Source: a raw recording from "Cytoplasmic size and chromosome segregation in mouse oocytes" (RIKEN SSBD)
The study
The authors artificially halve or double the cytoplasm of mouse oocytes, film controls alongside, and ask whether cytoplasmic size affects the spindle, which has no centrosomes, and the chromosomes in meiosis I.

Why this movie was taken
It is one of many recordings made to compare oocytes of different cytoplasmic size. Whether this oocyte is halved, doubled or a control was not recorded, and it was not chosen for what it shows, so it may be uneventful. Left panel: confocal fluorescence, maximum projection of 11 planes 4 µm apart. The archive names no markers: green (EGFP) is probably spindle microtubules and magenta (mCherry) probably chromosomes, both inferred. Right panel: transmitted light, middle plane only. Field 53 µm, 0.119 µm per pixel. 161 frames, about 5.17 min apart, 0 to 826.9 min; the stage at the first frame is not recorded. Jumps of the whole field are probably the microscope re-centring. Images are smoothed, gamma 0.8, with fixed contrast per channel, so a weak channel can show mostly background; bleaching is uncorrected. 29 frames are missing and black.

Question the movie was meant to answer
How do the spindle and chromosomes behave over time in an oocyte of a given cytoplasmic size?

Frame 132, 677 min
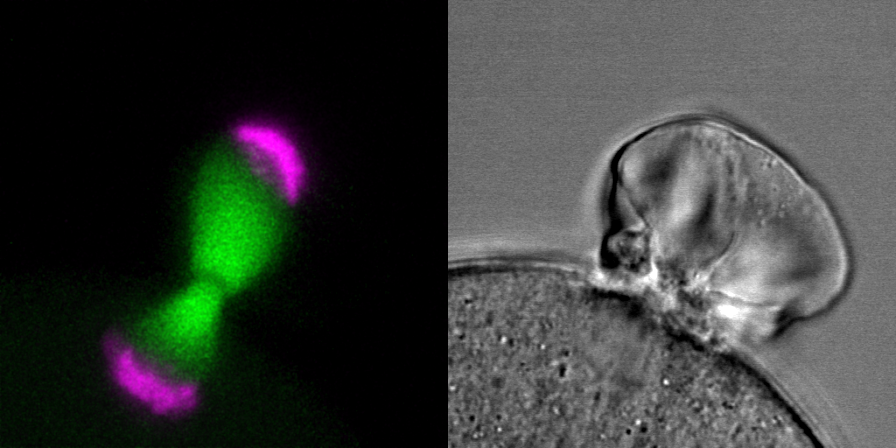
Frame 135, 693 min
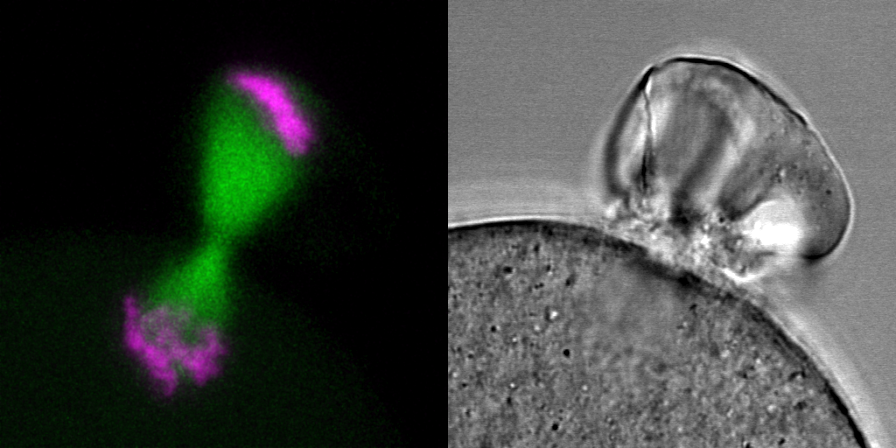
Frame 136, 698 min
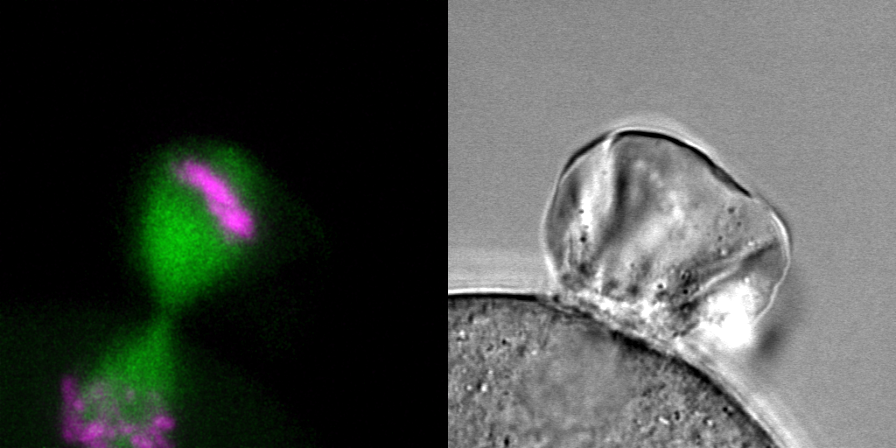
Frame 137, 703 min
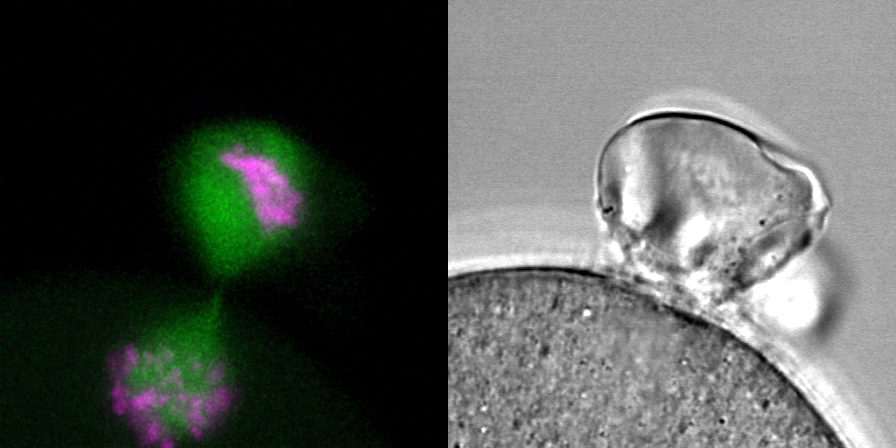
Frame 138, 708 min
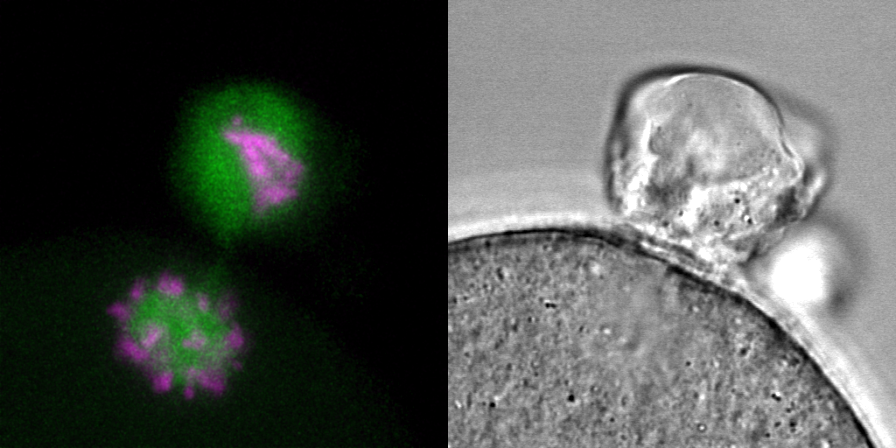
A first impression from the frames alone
The oocyte's chromosomes leave anaphase packing before the polar body's, while microtubules still join the cells. Frames: the inner set is ragged at 682 min and an open horseshoe at 693 min, while the outer set is still a compact bar at 698 min and loosens only at 703 min. A microtubule link persists to 703 min, so the difference arises before the link is dismantled. The oocyte set then forms a ring and a spindle; the polar body's never does while visible. Inference: local CDK1 reactivation, organising centres or cytoplasmic volume may differ across a narrow neck. A tilt of the inner set could exaggerate its spread but would not explain its separate bodies and later spindle.

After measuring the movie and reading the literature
Egg's chromosomes spread before the polar body's
In four of four mouse oocytes filmed, the chromosomes kept by the egg spread apart before those sent into the first polar body, and in three of the four this could be shown, by a measure that tilt alone should not fake, while microtubules still crossed the neck between them.

When a mouse oocyte finishes meiosis I it keeps one chromosome set and discards the other in a small polar body. Both sets start as compact plates. The first reader saw the oocyte's plate open first, while microtubules still joined the cells. The order is right in four of four oocytes; the 'before the link is lost' part holds in three of four by a measure that tilt alone should not fake, and in this movie only by texture.

The decisive test, 3D spread, cannot be run: the data are projections. In this movie the oocyte plate becomes ragged from frame 131, its filled fraction falling to 0.74 at 682 min, 0.62 at 693 min and 0.34 at 708 min, while the polar body's stays at 0.80-0.88. The neck then narrows from about 5 to 3 µm and becomes a thread at 703 min. Yet the oocyte set's longest dimension, which tilting a flat plate cannot increase beyond its diameter, passes its earlier maximum only at 708 min, when neck signal is at background; before that, tilt could explain the growth in extent, though not easily the separate bodies.

By the same measure the oocyte leads in all four: by roughly 16 min in L10, 21-26 in L30, 36-57 here and 55 in L3. The neck signal is still above background at the oocyte's spread in L3, L30 and L10. Clipping of the polar-body signal was tested and does not make the order.

The polar body is often late rather than incapable: in L10 its chromosomes spread even wider than the egg's, and in L3 they spread as a thin sheet. 'Never' applies only to a spindle in this movie while in view.

Cause is untested. Green returns to both sets within about a frame of each other in three of four oocytes, which argues against a simple delay of the polar body's whole cell-cycle switch; L10, where the polar body lags, goes the other way, and the green may include unbound protein. Confinement has support in L10 and L3. A local difference in CDK1, proteins or organising centres is possible. A microtubule link does not show that cytoplasm mixes.

The abstract does not mention this and the paper could not be read. The nearest paper opened, PMC10654508, shows new protein held on the egg side before abscission, so an early difference is plausible; the order and timing of chromosome spreading is what I did not find in print. Direct entry of the oocyte into meiosis II is known. This is a repeatable but modest finding in four oocytes of unknown size.

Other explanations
1. Tilt/projection. For: can explain growth in extent in main before frame 138; polar-body plates often edge-on, in L3 throughout. Against: longest dimension gives the same order 4 of 4; separate bodies seen on the oocyte side. About 0.06 for the order; about 0.2 for the pre-link start in main.
2. Clipping hiding polar-body texture. Against: clipping control and L10. <0.03.
3. Confinement in the polar body. For: in L10 spreading coincides with the polar body lengthening; in L3 the set spreads only as a thin sheet, 18 µm long and 3-4 µm wide. Against: in main the transmitted-light polar body is much wider than its bar. About 0.25.
4. Fewer organising centres or weaker microtubule forces. For: green returns but spreading lags. No marker. About 0.2.
5. Whole cell-cycle switch later in the polar body. For: L10. Against: near-simultaneous green return in 3 of 4. About 0.2.
6. Polar-body injury or degeneration. Against as cause of the order: in L10 its chromosomes later become distinct and spread to 296 µm², wider than the egg's. About 0.1.

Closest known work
NEAREST: PMC10654508 (opened, checks, passages): mouse meiosis I midbody cap. Same: egg/polar-body microtubule asymmetry before abscission; new protein kept on the egg side; live tubulin imaging to metaphase II. Left as new: timing of chromosome spreading in egg versus polar body, and its start before neck signal is lost; not found in the passages read.
PMC4418673 (opened in part): oocytes go straight from meiosis I into meiosis II with rapid spindle reassembly; CDK1 loss gives decondensation. No polar-body comparison in the passages read.
PMC6168559 (opened in part): CDK1 inactivation and post-anaphase spindle movement; earlier event.
PMC7253481 (opened in part): same laboratory; meiosis II cytoplasm has more spindle factors such as Prc1; no polar-body comparison found.
PMC3179692 (abstract only): forces of polar-body extrusion.

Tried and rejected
Minor-axis spread was unreliable when a set touched the edge or overlapped the other (L30 84-89, L3 82-88). The first neck finder locked onto its window edge in early frames and in L3 to frame 92; a check used a narrower window. The 'distal shell' green was contaminated and dropped. Fill as a timer in L3 was dropped because the polar-body plate stays edge-on; an earlier reading of '>50 min by fill' there is replaced by longest dimension. In main, the tilt-resistant test did not place the oocyte's spread before loss of the neck signal. Saturation and random order were tested and are not favoured. Cell size could not be assigned. Ten searches found no report of the order.

